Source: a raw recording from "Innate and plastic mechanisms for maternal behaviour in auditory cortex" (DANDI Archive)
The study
Mouse pups away from the nest emit ultrasonic distress calls, and virgin females can learn to retrieve them while co-housed with a mother and litter. The authors imaged excitatory or inhibitory neurons in auditory cortex of female mice during tones, pup calls and tempo-morphed calls, asking how much sensitivity to calls is innate and how experience and oxytocin shape it.

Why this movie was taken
It is one of many recordings made to compare call responses across animals and stages of co-housing. Mouse NV39 (C57BL/6) is a pup-naive virgin at baseline, before co-housing. Calls with changed intervals between syllables were played; the session name includes 61f, listed as a prototypical call, but sound times are not stored. In vivo two-photon imaging shows a calcium indicator (type not recorded) in excitatory neurons; a cell brightens as calcium rises with firing. One grey panel, about 3.9 frames per s, 59.14 s, from raw frames 438-671 of 2020. Scale and depth are not recorded. A 3-frame running mean (0.8 s) and slight spatial smoothing blur fast events. Contrast is fixed. Motion and bleaching are uncorrected, so tissue shifts can also change brightness. The excerpt was not chosen for its content and may be uneventful.

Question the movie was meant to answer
Do excitatory neurons in a naive female's auditory cortex change their calcium signal while tempo-morphed pup calls are played, and if so which cells and when?

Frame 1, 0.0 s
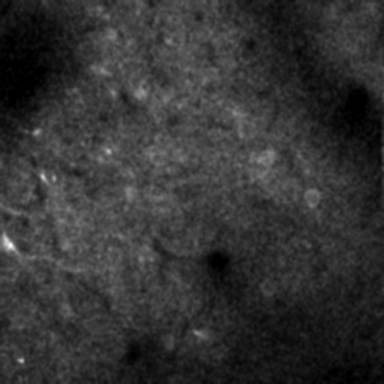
Excitatory neurons in the auditory cortex of a pup-naive virgin female are being filmed through a calcium indicator. Sound-driven input arrives mainly from the thalamus and from neighbouring cortical cells. When a neuron spikes, voltage-gated channels admit calcium, so its indicator brightens quickly and then fades over roughly a second as calcium is cleared. In other work, cortical excitatory cells fire sparsely, and many stay silent to any given sound. Here the calls' syllable spacing is altered, testing whether this cortex responds to call rhythm before any experience with pups.

At this moment few cell bodies stand out from the dim mesh of labelled dendrites and axons (neuropil). The clearest is a rounded soma with a brighter rim and a dimmer centre, as expected when indicator fills the cytoplasm but is kept out of the nucleus; a fainter ring lies below it. The brightest structure is a tapered body at the tissue edge with thin processes nearby, probably a soma or thick dendrite, and small bright spots may be dendrites or boutons cut in cross-section. Dark patches and bands are probably blood vessels, or their shadows. The population looks mostly quiet, but one frame cannot separate high calcium from strong expression or autofluorescence.

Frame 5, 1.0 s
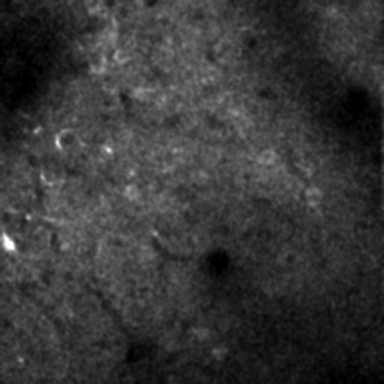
The brain probably shifted slightly in depth over this second, so the imaging plane now cuts different parts of the cells; a shared burst of firing is a poor explanation. Structures swap in both directions: the long neurite running from the bright edge body drops out after 0.5 s, the faint lower ring disappears and the rounded soma loses its clean outline, while a new ring around a dark, nucleus-like centre emerges from 0.5 s farther along the same tissue edge, several cell widths from the edge body. Fine dark lines, probably capillaries, sharpen in places, although the large vessel shadows hardly move sideways. Calcium clearance could dim a neurite, but it would not redraw vessels and cell outlines together. Small movements by an awake mouse, breathing or pulse commonly cause this.

The new ring, brightest along one crescent, and the brighter edge body could still include a calcium rise in the cytoplasm, but the plane change hides it. Neither can yet be called a call response.

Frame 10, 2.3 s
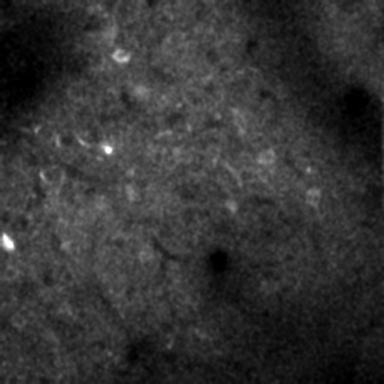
The tissue is probably still drifting in depth, which explains most of this interval better than call-driven firing. Fine neurites beside the bright edge body fade by about 1.8 s, while thin processes and small somata come into view mid-field by 2.3 s. One capillary shadow fades as the branch beside the round vessel stays sharp. The edge body itself stays bright.

Two structures are the best candidates for added calcium. Near the upper vessel shadow, a partial crescent closes into a soma-like ring by about 1.5-1.8 s and then holds, and a compact spot, probably a dendrite in cross-section or a small cell body, swells and brightens until about 2.0 s. A short burst could do this, but so could each structure rising into the plane, and neither has yet faded as a transient should.

The earlier crescent-edged ring may not be a soma: its bright arc dims while a curved process on its far side strengthens toward the compact spot, so it could be a looping neurite.

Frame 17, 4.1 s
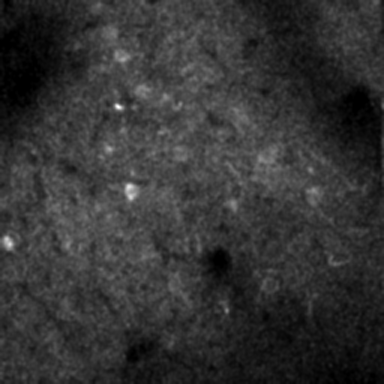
The plane is probably still moving through the tissue, but one cell body now makes a stronger candidate for a real calcium rise. This small soma, tapered like a pyramidal cell, stays faint in the same place until about 3.6 s, then brightens sharply by 3.8-4.1 s, as a burst of spikes would make it do. However, its outline sharpens and a dark, capillary-like line appears beside it at the same time. Fine neurites and a faint ring also emerge on the far side of the round vessel, so a depth shift could account for all of this.

The two earlier candidates both fade. The compact spot dims from 2.6 to 3.6 s, a pace that fits calcium clearance, but the neighbouring processes vanish with it, favouring loss of focus. The soma-like ring softens later. A small mid-field soma briefly brightens near 2.6-2.8 s and dims by 3.6 s, possibly a weak transient. Most other cells show no clear rise, so no population-wide response is evident.

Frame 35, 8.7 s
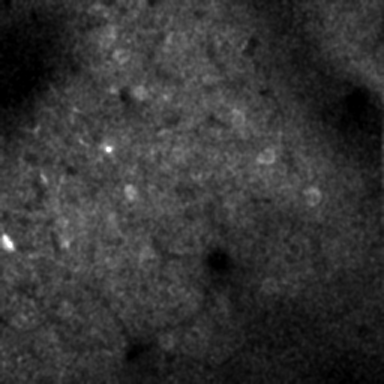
Three excitatory neurons may have fired bursts within about a second of each other, and the tapered soma now gives the best evidence so far for a calcium transient. It peaks near 4.6 s, loses half its rise by about 6.4 s, and keeps fading in place to about 8 s while its outline remains visible, as expected when spiking stops and calcium is pumped out. A third small body with a thin process attached flares to a peak near 5 s. The mid-field soma on the vessel side peaks last, near 5.4 s, and fades out by about 7.9 s. Shared input, perhaps a call, could link them, but sound times are missing, the peaks are staggered by nearly a second, and most cells do not join in.

Depth movement still competes: the thin process is mostly lost by 5.6 s, and the edge body dims until about 7 s, then returns strongly by 8.7 s. By 8.7 s, nucleus-sparing rings are clearer and a compact spot, probably a neurite in cross-section, is sharp. The plane therefore probably moves back and forth rather than drifting steadily, as I suggested earlier.

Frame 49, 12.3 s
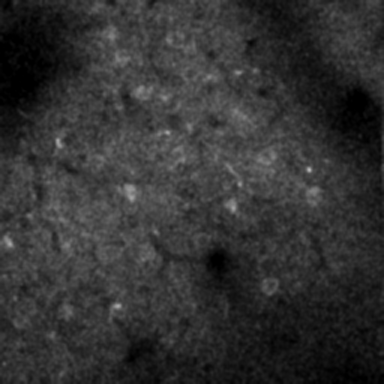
The imaging plane probably moved again, back to a depth like that around 4-6 s, and this weakens my earlier case for shared bursts. From 9.2 to 11.0 s the compact spot and fine neurites vanish and the tapered soma nearly fades. By 11.8 s a curved process, scattered neurite spots and a crisp nucleus-sparing ring beyond the round vessel come into view together, while the edge body keeps dimming. The tapered soma and mid-field soma again brighten as the edge body weakens, so their earlier rise and fall may largely have been depth movement rather than calcium entry and clearance.

Timing offers a narrower clue. The mid-field soma is still faint at 11.8 s and brightens by 12.3 s, although the thin process near it was already in view. A short burst could explain that lag, but so could continued drift, since the curved process fades meanwhile. Most cells show no clear calcium rise, so no call response can be assigned.

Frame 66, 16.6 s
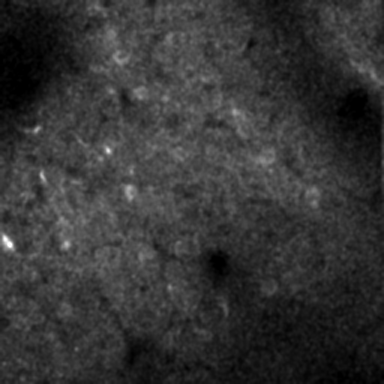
The imaging plane probably kept moving in depth, but two excitatory neurons now rise and fall out of step, so a single shared cause, either common input or uniform movement, explains them less well. The tapered soma brightens to a peak near 13.1-13.8 s, fades until barely visible by 15.9 s, then partly recovers by 16.6 s. The mid-field soma dips at 13.1 s, peaks near 14.3 s, then fades away without recovering. Separate bursts followed by calcium clearance could do this, but so could a tilting plane crossing each cell at a different time.

Movement is clearest where neurites near the edge body appear from 15.1 s and a compact spot sharpens by 16.6 s, while the nucleus-sparing ring beyond the round vessel weakens. The edge body brightens strongly alongside these neurites, so focus is the likelier cause. Its rise as the tapered soma recovers breaks the opposing pattern I used at 12.3 s. Most somata show no clear rise, so there is still no identifiable call response.

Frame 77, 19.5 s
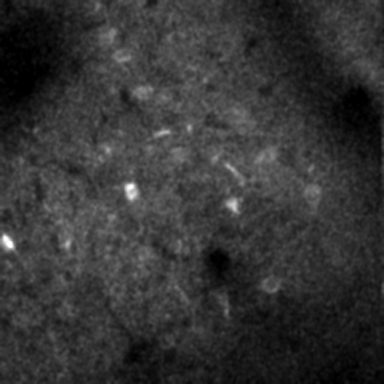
The tapered soma and the mid-field soma probably came back into the imaging plane together, perhaps with a calcium rise on top. First the tissue moved away: the compact spot and the neurites near the edge body are strongest at 17.2 s, then fade along with the tapered soma by 18.9 s. The mid-field soma reappears faintly at 17.7 s and stays weak. Between 18.9 and 19.5 s both cells brighten sharply, but thin neurites and the nucleus-sparing ring beyond the round vessel emerge in the same step, while the capillary branch beside that vessel blurs.

A burst remains plausible in the tapered soma, because it was already outlined at 17.2 s yet is far brighter now, while several somas higher in the field change little. This joint rise weakens the out-of-step firing I suggested at 16.6 s. The same group also appeared near 5 and 12-14 s, so shared input, perhaps a call, or a recurring movement could link them; without sound times, neither can be chosen.

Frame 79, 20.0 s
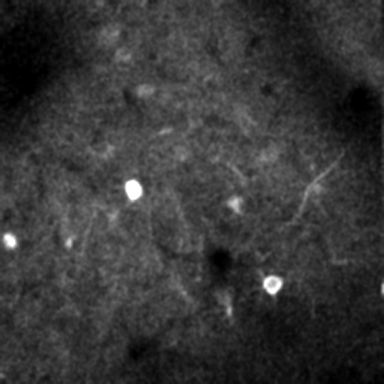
At least two excitatory neurons, and probably a third, fired strong bursts together, the most convincing calcium rise so far. The nucleus-sparing cell beyond the round vessel goes from a faint ring at 19.5 s to an intense one by 20.0 s, while keeping its place beside the vessel and its dimmer nucleus. The soma farther from that vessel, which I take to be the tapered one, fills to saturation by 19.7 s. A third body, cut by the tissue edge on the far side of the ring-shaped cell, also lights up where nothing showed before. Calcium entering through voltage-gated channels during spiking would brighten the cytoplasm this way; the running mean blurs the true onset.

The animal probably moved, because the whole tissue slides sideways in the same half second by about a fifth of a soma's width. A long branching neurite sharpens and the edge body changes shape, so depth shifts too. Focus alone struggles to explain the ring-shaped cell: the mid-field soma, the small edge-side body and the process below the round vessel were also in view near 4.6 s, so the plane was similar then, yet this cell was barely visible. The upper somata barely change. Shared input, from a call, arousal or the movement itself, could recruit this sparse set, but that is a guess; fading in place would strengthen the case for transients.

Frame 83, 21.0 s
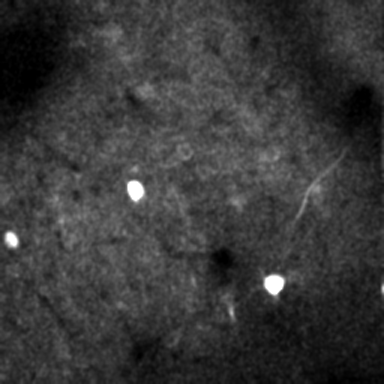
Three excitatory neurons probably now hold high calcium, and the cell beyond the round vessel gains more signal early in this interval. Its dim nuclear centre nearly fills by 20.2 s and is lost by 20.5 s, after which the whole soma stays saturated. Continued spiking, or a rise blurred by the running mean, could add light from cytoplasm above and below the nucleus, but the plane may also have moved off the nucleus toward one end of the cell. The tapered soma stays saturated throughout, so saturation hides whether either cell is still rising or has begun clearing calcium. The body cut by the tissue edge is still gaining signal at 21.0 s.

The tissue keeps sliding sideways, now by more than a quarter of a soma's width, and depth changes with it: the mid-field soma fades along with nearby neurites, while a faint nucleus-sparing ring emerges higher in the field by 20.7-21.0 s. The bright cells persist through that change, which favours real calcium rises over a brief pass through focus. Most other somata stay dim, so activity looks sparse, but the fade in place needed to confirm transients has not appeared, and no call can be linked to them.

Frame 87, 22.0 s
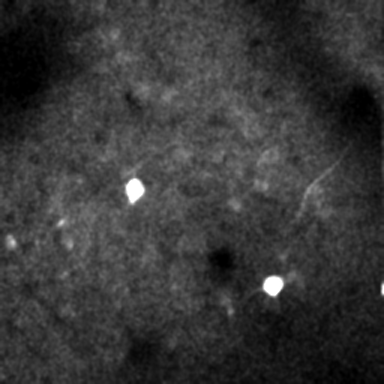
The bright excitatory neurons probably still hold high calcium, but the expected fade has not come. The two complete somata have now stayed saturated for about two seconds, longer than one brief burst would usually last with a fast indicator, and the body cut by the tissue edge has saturated as well. Continued spiking or slow clearance from a high peak could sustain this, though saturation would hide a partial fall. The neuropil also brightens slightly across the field, peaking near 21.5 s, but it swelled similarly near 17 s without any bursts, so this need not be shared synaptic activity.

Depth movement is still changing which part of the tapered soma is sampled: the cell is a smooth oval at 21.5 s, then a pointed end emerges by 22.0 s, possibly the base of a dendrite or axon. A thin neurite sharpens beside its opposite end, while the faint ring higher up and the long branching neurite weaken.

The edge body fades steadily as a nearby compact spot and small body appear, so calcium clearance and loss of focus both remain possible. The tissue has slid partly back by 22.0 s but stays displaced, so a lasting shift onto strongly labelled parts of the cells still has to be excluded.

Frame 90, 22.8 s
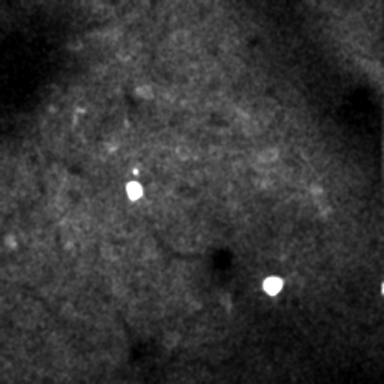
The imaging plane is probably moving toward one end of the tapered soma and now cuts a strongly labelled process beside it. A compact spot appears at 22.3 s on the side opposite the cell's pointed tip and is sharp by 22.5-22.8 s, while the tip shortens and the soma's outline shrinks slightly. The spot may be this cell's own dendrite in cross-section, sharing its high calcium or heavy indicator load. A spike spreading from soma to dendrite takes milliseconds, so it would not arrive over two seconds after the soma lit up. A separate neurite with its own calcium rise remains possible.

The wider tissue supports a depth change: the long branching neurite fades, the capillary branch beside the round vessel darkens, and a faint ring and short processes emerge higher up. Both bright somata stay saturated through this, nearly three seconds on, so clearance is still not visible and sustained firing cannot be told from strong expression. Most other cells remain dim.

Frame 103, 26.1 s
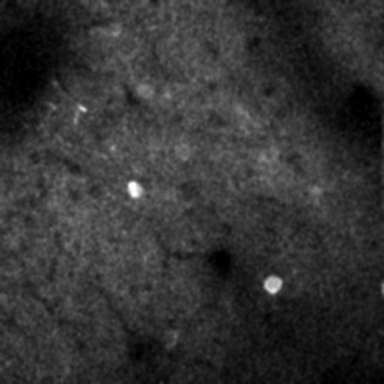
The bright excitatory neurons are probably clearing calcium now, giving the fade in place I had been waiting for. The cell beyond the round vessel begins to dim near 24 s, loses its last saturated part by about 25.9 s and is an even grey by 26.1 s, keeping its rounded outline while the vessel and its capillary branch stay put. The body cut by the tissue edge fades a little sooner, from about 23.5 s. Pumps and exchangers lowering calcium after a burst would do this. The tissue holds roughly the same sideways displacement while these cells lose their signal, which weakens the idea that a shift onto strongly labelled parts explains the brightness.

The tapered soma shrinks and turns uneven over the same seconds, with one side still saturated at 26.1 s, so it is falling slightly later or from a higher peak. Staying this bright for about six seconds suggests prolonged firing or unusually slow clearance. The compact spot beside it fades first, nearly gone by 23.8 s; a thin dendrite can clear calcium faster than a soma, but loss of focus is as likely, because neurites near the upper vessel sharpen meanwhile. Few other cells change, so activity stays sparse and unassigned to any call.

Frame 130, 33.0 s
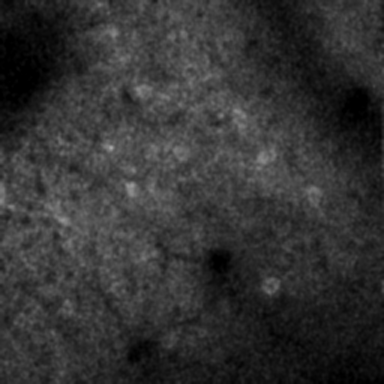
The bright excitatory neurons keep returning toward baseline, and the cell beyond the round vessel now gives the strongest evidence for a real calcium transient. From 26.1 to 33.0 s it fades in place from bright grey to a faint ring, regaining its dimmer nucleus while the neighbouring vessel and other somata persist. This recovery argues against the permanently bright, indicator-filled nucleus of an unhealthy cell, and suggests the centre was hidden at 20.5 s mainly by saturation and blur. The tissue slides most of the way back to its old position only after about 28 s, when over half of the signal has already gone, so that return cannot account for the main fall.

The fall is not smooth. The tapered soma dims until about 27.4 s, rebounds to a peak near 28.9 s and slightly again at 30.5 s, then weakens by 33.0 s. The cell beyond the vessel pauses and rises a little at the same 28.7-28.9 s. Small neurite spots surface at those moments, so depth movement explains the shared wobble better than fresh bursts, though a little shared firing is possible.

A return taking about 13 s from onset is slow for one burst; waning spiking or calcium clearance slowed by indicator binding probably prolonged it. Most other somata stay faint, and no call can be assigned.

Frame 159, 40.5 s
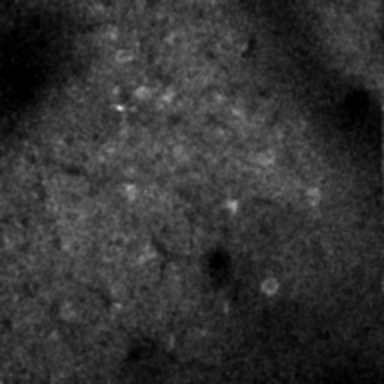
Two excitatory neurons probably had brief calcium rises, and the cell beyond the round vessel rebounded weakly. The clearest is a pyramidal-shaped soma beside the capillary branch. It stays faint until 35.3 s, brightens in place to a peak near 36.1 s with a short process showing at its apex, and is back to its earlier level by 37.9 s. It had stayed near that faint level through all the earlier depth changes, so a burst explains this better than focus. The tapered soma climbs more slowly, from about 34 s to a peak near 36.6 s, then dims in place by 39 s. Neurite spots appear beside it near 35.3-35.8 s, so movement contributes, but they have mostly weakened by 36.9 s while the soma remains bright.

The cell beyond the round vessel brightens first, near 34.7 s, and has faded again by 39 s; this gain is only about a tenth of its earlier one, so the strong joint activation is not repeated. Depth movement could lift it, because the mid-field soma also shows briefly near 35 s.

Movement continues: a body cut by the tissue edge, with a beaded neurite, is visible at 33.0 s and soon lost, a compact spot peaks at 37.9 s and is gone by 40.5 s, and a ring comes into view higher up. The mid-field soma returns by 40 s with other spots. Activity remains sparse, with no call assignable.

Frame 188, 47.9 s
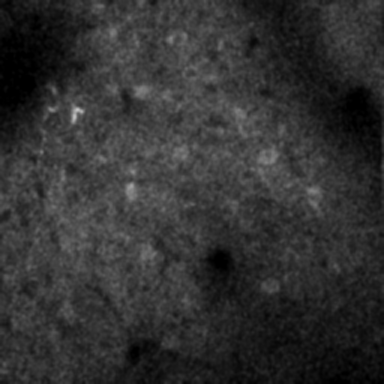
The tapered soma probably had another modest calcium rise, partly hidden by movement. It is faint at 40.5 s, bright at 41.7 s, dim at 43.0 s and brightest near 44.2 s, then falls in place, with a smaller rebound near 46.3 s, and is faint by 47.1 s. The dip at 43.0 s is better explained by lost focus than by two separate bursts, because beaded neurites appear elsewhere then, and this cell took many seconds to clear its earlier large signal. At 40.5 and 44.0 s the mid-field soma and the ring beyond the round vessel are both in view, suggesting similar depths, yet the tapered soma is more than twice as bright above its surroundings at 44.0 s, which favours added calcium.

The mid-field soma vanishes by 42 s, returns to a peak near 44.5 s and is nearly gone by 46.6 s. That peak is its brightest so far and comes with the tapered soma's, so a small burst may add to the movement. The cell beyond the vessel stays weak, so the strong joint activation does not recur. A nearby upper soma holds steady throughout, and new neurites surface at the tissue edge by 47.9 s. Activity remains sparse, with no call assignable.

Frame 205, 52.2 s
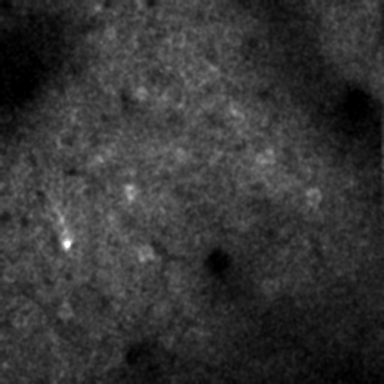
A lower soma probably fired a brief burst near 49.5 s. It appears at 49.2-49.4 s, brightest at one end, peaks near 49.9 s, loses half its signal by about 50.6 s and is nearly gone by 51.5 s, all in place. Forked neurites at the tissue edge hold steady from 47.9 s until about 50.2 s, so the plane does not leave them as the soma rises. The mid-field soma brightens modestly at the same time and fades first, and some small spots appear, so a brief depth shift may contribute.

A small body with a thin process tapering away toward the tissue edge then lights up, faintly from 51.7 s and very brightly by 52.2 s. It lies where the body with an attached process flared near 5 s, so it is probably the same neuron and its dendrite. A burst would add calcium to both parts, but the plane is also moving: the forked neurites finish fading and a dark, capillary-like line appears beside the tapered soma, which brightens in the same step. Only persistence and fading in place would support a transient.

The cell beyond the round vessel weakens while somata farther up persist, so activity remains sparse and unassigned to any call.

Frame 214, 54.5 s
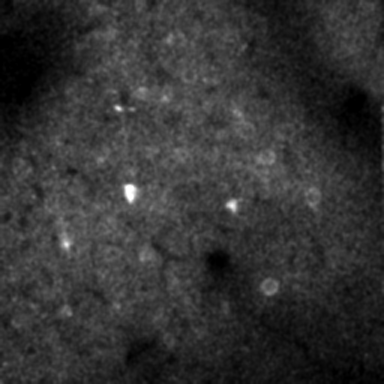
The tapered soma is very probably undergoing another calcium rise. It was already outlined at 52.2 s, then brightens step by step in place until its two lobes merge into a saturated body by 54.3-54.5 s, as continued spiking could produce. A similar view existed at 40.5 s, with the same paired neurite spots beneath the upper dark patch, the mid-field soma and the ring beyond the round vessel all visible, yet the tapered soma was then less than a third as bright above its surroundings. Focus therefore explains this rise poorly.

The mid-field soma emerges at 53.0 s and is bright by 53.5 s, while the cell beyond the round vessel regains a clear nucleus-sparing ring, far weaker than at 20 s. The three cells have brightened together before, near 12-14 and 19-20 s, so shared input remains possible, although the last two could largely be returning to the plane. Movement is evident: a crescent-shaped process appears at 52.7 s and is gone by 53.8 s, then the paired spots surface. A faint process runs from them toward the tapered soma, possibly its dendrite. The lower soma shows again faintly near 53.5 s.

The small body that lit up at 52.2 s peaks near 52.7 s and fades in place, outlasting the crescent, which favours calcium clearance over loss of focus. Most somata change little, and no call can be assigned.

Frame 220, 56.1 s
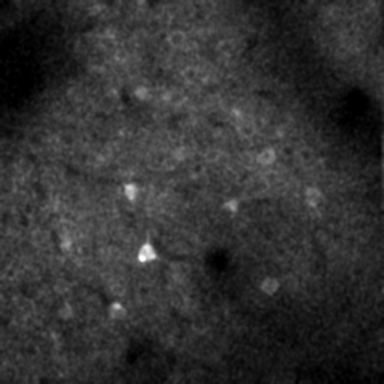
Two excitatory neurons probably fired bursts almost together, and the one beside the capillary branch gives the cleanest onset so far, because the tissue hardly moves sideways. This is the pyramidal-shaped soma that brightened briefly near 36 s. It is a faint, nucleus-sparing cell at 54.5-54.8 s, then brightens from 55.0 s to a peak near 55.6-55.8 s, more than twice the size of its earlier rise. A thin, probably apical dendrite and a shorter basal process light up with it, then weaken by 56.1 s. Spikes travelling back into dendrites open calcium channels there too, which would explain this joint rise. The second is the lower soma that flared near 50 s. It brightens from one edge at 55.0 s, peaks at 55.6 s and is already dimming by 56.1 s. At 36 s the pyramidal-shaped cell rose without it, so the two are not always recruited together.

Movement still contributes: the paired neurite spots disappear, and the cell beyond the vessel loses its dark centre while dimming. The tapered and mid-field somata fade in place, through calcium clearance or lost focus. Activity has therefore passed to other cells, while most change little. Shared call input is possible, but cannot be assigned.

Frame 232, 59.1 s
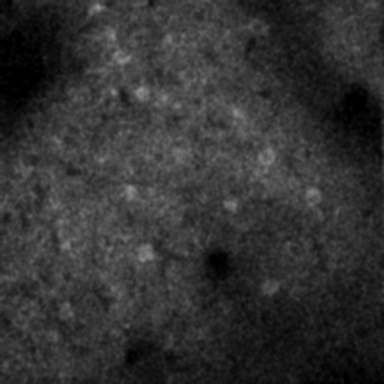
The pyramidal-shaped neuron beside the capillary branch is probably clearing calcium after its burst, completing the movie's clearest brief transient. Its thin dendrite is lost by 56.6 s; the soma falls to half its rise about 0.8 s after the peak, is dim by 57.6 s and levels off as a faint body by 58.1-59.1 s. It holds its place while the neighbouring capillary stays visible, so loss of focus explains this less well. The soma that rose with it is nearly gone by 57.1 s, apart from a weak return near 58.4 s, and the tapered soma fades more slowly.

This cell's rise near 36 s also ended within about two seconds. In other work, GCaMP6 signals in mouse cortex fall to half in roughly 0.1-1.8 s, depending on version and expression [PMC4177405]. The 13 s return after 20 s therefore probably reflected prolonged firing more than a slow indicator, although the indicator here is unrecorded and buffering may differ between cells.

Movement persists: the mid-field soma dims, then returns by 58.6 s, as edge neurites come and go and a small ring appears higher up. Overall, a few neurons in this naive cortex probably change their calcium while most stay quiet, but without sound times none can be called call-responsive.

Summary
Excitatory neurons in auditory cortex integrate thalamic and local cortical input. When they spike, calcium enters through voltage-gated channels and brightens the indicator, then pumps and exchangers clear it. In this naive female, activity looked sparse against frequent depth movement. Until about 19 s, the tapered soma and mid-field soma repeatedly rose and fell, and the ring-shaped cell beyond the round vessel came and went faintly; neurites changed with them, so focus explains much of this. Near 19.5-20 s, as the whole tissue slid sideways, the tapered soma, the ring-shaped cell and a third body cut by the tissue edge brightened strongly together. All three stayed very bright to about 23 s and dimmed from about 23.5-24 s. The ring-shaped cell regained its dimmer nucleus and was a faint ring by 33 s, while the tapered soma fell less evenly. The tapered soma probably had smaller rises near 36.6, 44 and 54.5 s. The pyramidal-shaped neuron beside the capillary branch brightened briefly near 36.1 s and more strongly at 55.0-55.8 s with its dendrite, each time fading within about two seconds. A lower soma flashed near 49.9 s and again at 55.6 s. Most other somata changed little.

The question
The movie answers this partly. Some excitatory neurons very probably change calcium during the recording. The ring-shaped cell is barely visible at 4.6 s and saturated at 20.5 s although landmarks show a similar plane, and it is a ring again at 40.5 s. The tapered soma saturates in the same event and is three times brighter at 54.5 s than in a similar view at 40.5 s. The pyramidal-shaped neuron gives two brief transients, near 36 and 55.8 s. Whether calls caused any of this is not answered at all. Sound times are missing, so neither evoked and spontaneous firing nor different call tempos can be compared. Uncorrected depth movement also makes the mid-field soma's changes uncertain, and dim cells may have had responses too small to see.

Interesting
Three well-separated cells brightened almost together and took many seconds to recover. This could mean a sparse, co-active ensemble or abnormal prolonged firing. I am fairly sure of the joint rise, but unsure of its cause; repeated call trials with simultaneous electrical recording would test it.

The joint event began with a sideways slide of up to about a third of a soma's width, which had mostly reversed by 34 s. In a second recording of the same field in this mouse, the ring-shaped cell saturates just as the tissue slides the same way, and the tapered soma does so about two seconds before. Twitches can be spontaneous or triggered by sound, and some auditory cortex neurons follow them [PMC13326863], so arousal or movement could drive these cells, with or without a call. The moved plane could exaggerate brightness, but the cells dimmed from 24 to 27 s while the displacement held. Confidence is moderate for the link with movement and low for its cause; record whiskers, running, pupil size, sound times and a calcium-insensitive second fluorophore.

The pyramidal-shaped neuron's dendrite lit with its soma and was lost sooner. Back-propagating spikes and faster dendritic clearance could explain this, as could focus loss. Confidence is moderate for the joint rise, low for the mechanism; fast volumetric imaging with patch recording would test it.

